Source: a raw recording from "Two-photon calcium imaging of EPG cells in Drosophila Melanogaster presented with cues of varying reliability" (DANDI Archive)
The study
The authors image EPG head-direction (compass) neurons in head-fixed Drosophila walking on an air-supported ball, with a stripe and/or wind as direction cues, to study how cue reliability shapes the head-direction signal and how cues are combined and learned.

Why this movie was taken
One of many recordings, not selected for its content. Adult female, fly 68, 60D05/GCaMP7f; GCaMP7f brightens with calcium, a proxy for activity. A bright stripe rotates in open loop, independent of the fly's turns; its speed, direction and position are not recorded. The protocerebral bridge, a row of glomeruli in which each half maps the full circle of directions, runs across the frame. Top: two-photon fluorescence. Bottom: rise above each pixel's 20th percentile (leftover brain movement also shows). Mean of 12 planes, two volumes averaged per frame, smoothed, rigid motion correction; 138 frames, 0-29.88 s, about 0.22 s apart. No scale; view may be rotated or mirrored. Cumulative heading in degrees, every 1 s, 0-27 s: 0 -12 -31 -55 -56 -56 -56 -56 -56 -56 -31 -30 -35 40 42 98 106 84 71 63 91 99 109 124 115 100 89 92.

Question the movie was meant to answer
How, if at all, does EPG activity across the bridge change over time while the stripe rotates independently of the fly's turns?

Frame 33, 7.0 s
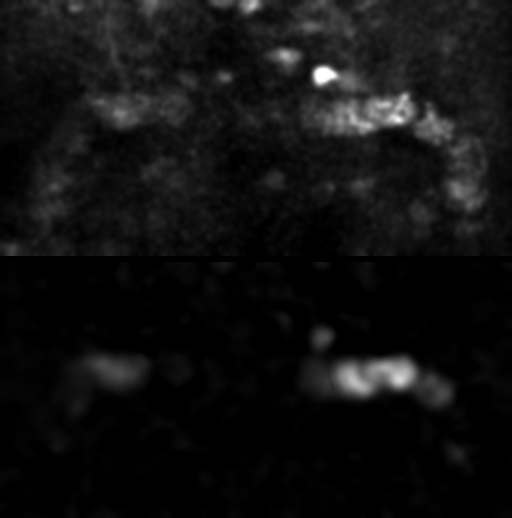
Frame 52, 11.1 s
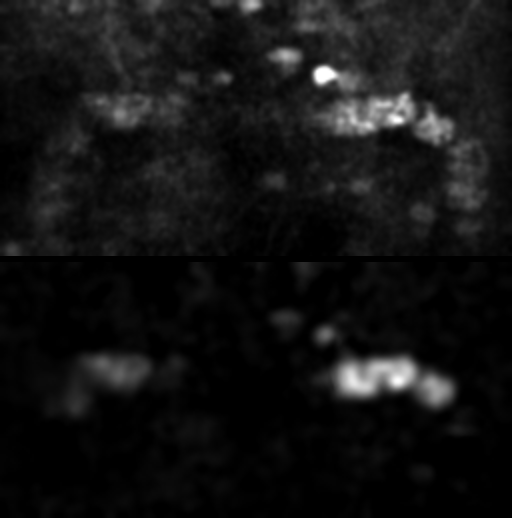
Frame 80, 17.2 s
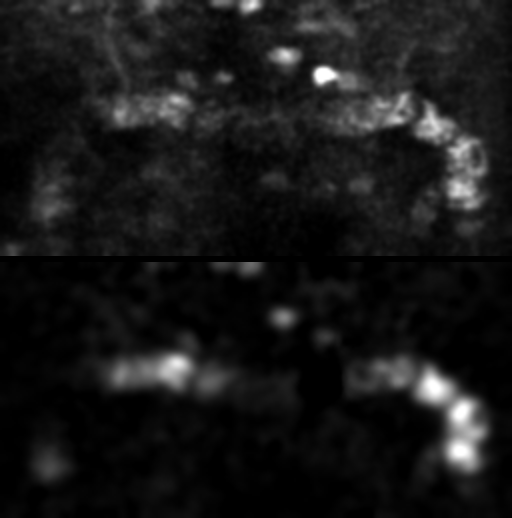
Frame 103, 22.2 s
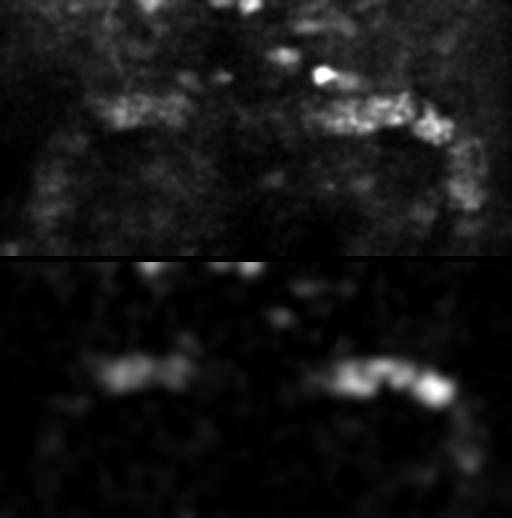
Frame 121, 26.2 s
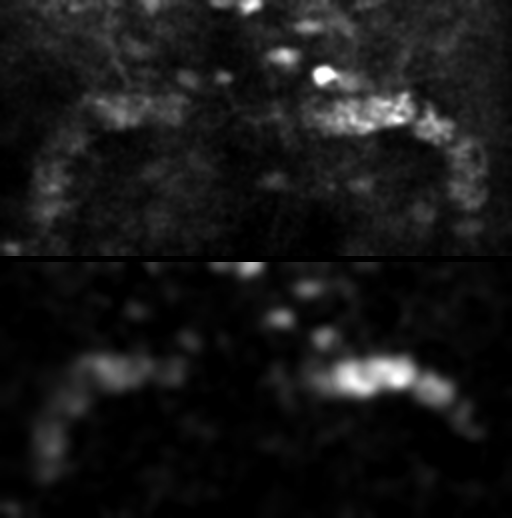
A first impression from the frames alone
Swings and turns may be one mechanism: a rotating visual vector added to a held heading vector, close to the capture threshold. Several returns are dim and diffuse (5.9 s, 9.6 s, and the break-out at 12.2-12.9 s), while forward passes are compact and bright (3.3, 9.4, 10.9 s). Adding a fixed vector to a rotating one predicts slow forward motion, fast returns, weak summed activity when the two oppose, swings if the rotating vector is smaller, and full turns if it is larger. In this simple geometry a swing of 100-120° implies a ratio near 0.8, so a modest gain change would switch swinging to winding. This offers an alternative to a stripe simply too fast for the attractor, and touches the study's question, because bump strength would fall with cue conflict. The visible slides at 7.2-7.9 and 26.4-27.0 s stay fairly bright, which counts against a pure version. Uneven expression and calcium decay also confound amplitude.

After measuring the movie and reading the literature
Fly compass swings when tugged between two directions
While a bright stripe circled a fly, its compass signal repeatedly followed the stripe part of the way and slipped back, as if a fixed pull competed with a moving one; the signal was usually weaker on the way back, but not as weak as plain adding of the two pulls would make it.

Two tests this idea needs cannot be run here: stripe contrast was not varied, and stripe position is not recorded. So the cause of switching between swings and full turns, and the identity of the anchor, are untested.

What is seen: the compass bump in each half of the fly's bridge swings and returns once per 1.9-s beat on 11 of 15 beats and makes near-full turns on 3. Three more rotating-stripe movies, including two other flies, also mix swings and full turns.

The reader's geometry holds up in the first twelve seconds. A rotating pull alone fits poorly (R2 0.08-0.19); adding an anchor raises it to 0.70-0.76. Averaging a fixed and a rotating direction at constant length gives 0.74 and a ratio of 0.85, near the reader's 0.8. A stripe simply too fast is a poor sole explanation, since another fly follows the same beat on 11 of 15 beats and a third swings at a beat three times slower.

The amplitude claim is half right. Returns are weaker than forward passes on 21 of 24 swing beats in four movies, by about 13% in the main movie and 20-36% in the others. In the main movie the pooled difference is not significant unadjusted, and part goes with speed. Total bridge activity does not fall.

Plain addition at a fixed ratio predicts much more: returns at 0.17-0.46 of forward strength and a circular path in the population-vector plane. The data exceed the linear controls in return strength on 23 of 24 beats and in flattening on 24 of 24. Constant-height controls blurred by frame averaging and calcium decay reproduce the main movie well, and 20 of 24 beats are flattened at least as much as their lower limit. But two movies dim more than the control at ratio 0.85, so some true weakening under conflict is not excluded, and whole-window fits often tie. A linear sum with a moving anchor was not simulated.

The anchor remains open. In one fly all four swing midpoints sit within 10 degrees while heading changes by about 100, favouring a fixed place or incomplete stripe map; in the main movie they occupy two places, and subtracting heading was uninformative.

Averaging two volumes and slow calcium decay could produce the dimming. Normalisation could not alone produce the shape, which survives four normalisations and appears in both bridge halves.

The source paper describes this stimulus and points to Extended Data Fig. 7, which I could not see. The nearest paper I opened, PMC10291719, models vector-sum cue integration without imaging a rotating cue. What remains new is a per-beat account of swings in 24 beats from three flies: a useful case of a known kind.

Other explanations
- Literal linear sum of fixed and rotating activity (the finding's pure form), fixed ratio: against it 24 of 24 beats by shape and 23 of 24 by brightness. Probability 0.05. A mixed form with some true dimming at conflict: 0.3.
- Stripe simply too fast for the attractor: 15981933 makes full turns on 11 of 15 beats at the same 189 deg/s, 15982060 swings on 3 of 5 beats at 63 deg/s (1 of 4 with shifted beat start), and an unanchored pull would drift forward each beat. Probability 0.05 as sole cause; per-fly limits may contribute.
- Incomplete or distorted stripe map, blind sector, or fixed arena cue as the anchor, with no held heading: probability 0.4 as its identity, overlapping the best explanation. For: in 15981933 all 4 swing midpoints lie at 165-175 deg (concentration 1.00) while heading spans 103 deg. Against: in main, midpoints are near 90 deg for some beats and near 270 for others.
- Held heading updated by the fly's turns: probability 0.25 as identity. Tested by subtracting heading from the midpoint with either sign: main concentration 0.46 raw, 0.52 and 0.55 after (permutation p 0.06 and 0.05, both signs alike, so uninformative); 15981933 1.00 falls to 0.79 and 0.82 (p 0.72, 0.34); others turn too little. Inconclusive: full turns may reset a held vector.
- Movement blur as cause of dimming: 0.7 in main, 0.5 in the other movies.

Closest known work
- PMC10291719 (opened, passages), nearest: insect compass model where cues combine as a vector sum, with joint reliability falling with conflict, i.e. the finding's equation. Differs: model plus dung-beetle behaviour, static conflicts, no imaging under a rotating cue.
- PMC12321575 (opened, parts): source paper; cue weighting and attractor model. Differs: conflict by cue shifts and pairings over minutes.
- PMC3866453 (opened, passages): rodent head-direction attractor model; partial shifts under conflict, capture by strong cues. Differs: species, static conflict.
- PMC11365315 (ring attractor with cue conflict) and PMC10175609 (locust compass and optic flow): search abstracts only, not opened.
- PMC9992764 (Bayesian ring attractor): could not be opened.
Left as new: anchored swings alternating with full turns at one beat, and their flattened, non-circular path.

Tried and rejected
- PVA with 12 unequal phase bins replaced by a density-weighted vector and von Mises fit (failed attempt).
- Partial normalisation: exponent 0.05, no BIC gain.
- Whole-window fits: linear and constant-length tie or nearly so in 15982108, in 15981933 at 15-29.5 s, in 15982060 and main 12.5-21 s; not counted as support.
- My earlier statement that returns hardly dim was too strong: per-beat ratios in other movies are 0.39-0.79 for 10 of 10 fast-beat swings.
- My earlier reading that the anchor does not follow heading is withdrawn as inconclusive.
- Gain change as trigger: mean |z| rises from 0.36 to 0.42 in main, but 15982108 makes near-full turns at |z| 0.16-0.18, so strength alone does not predict turning. Unwrapping is ambiguous at main 14.4, 28.8, 29.9 s and several steps elsewhere.
- Width hits a grid ceiling (159 deg in main), so it is weak evidence.
- Data handling: baseline subtraction and normalisation alone do not make the shape (four normalisations, both halves), but averaging two volumes plus calcium decay can make the dimming. Mean of 12 planes could hide depth motion; synchronous background change was not seen. The 30-s excerpt gives few beats.

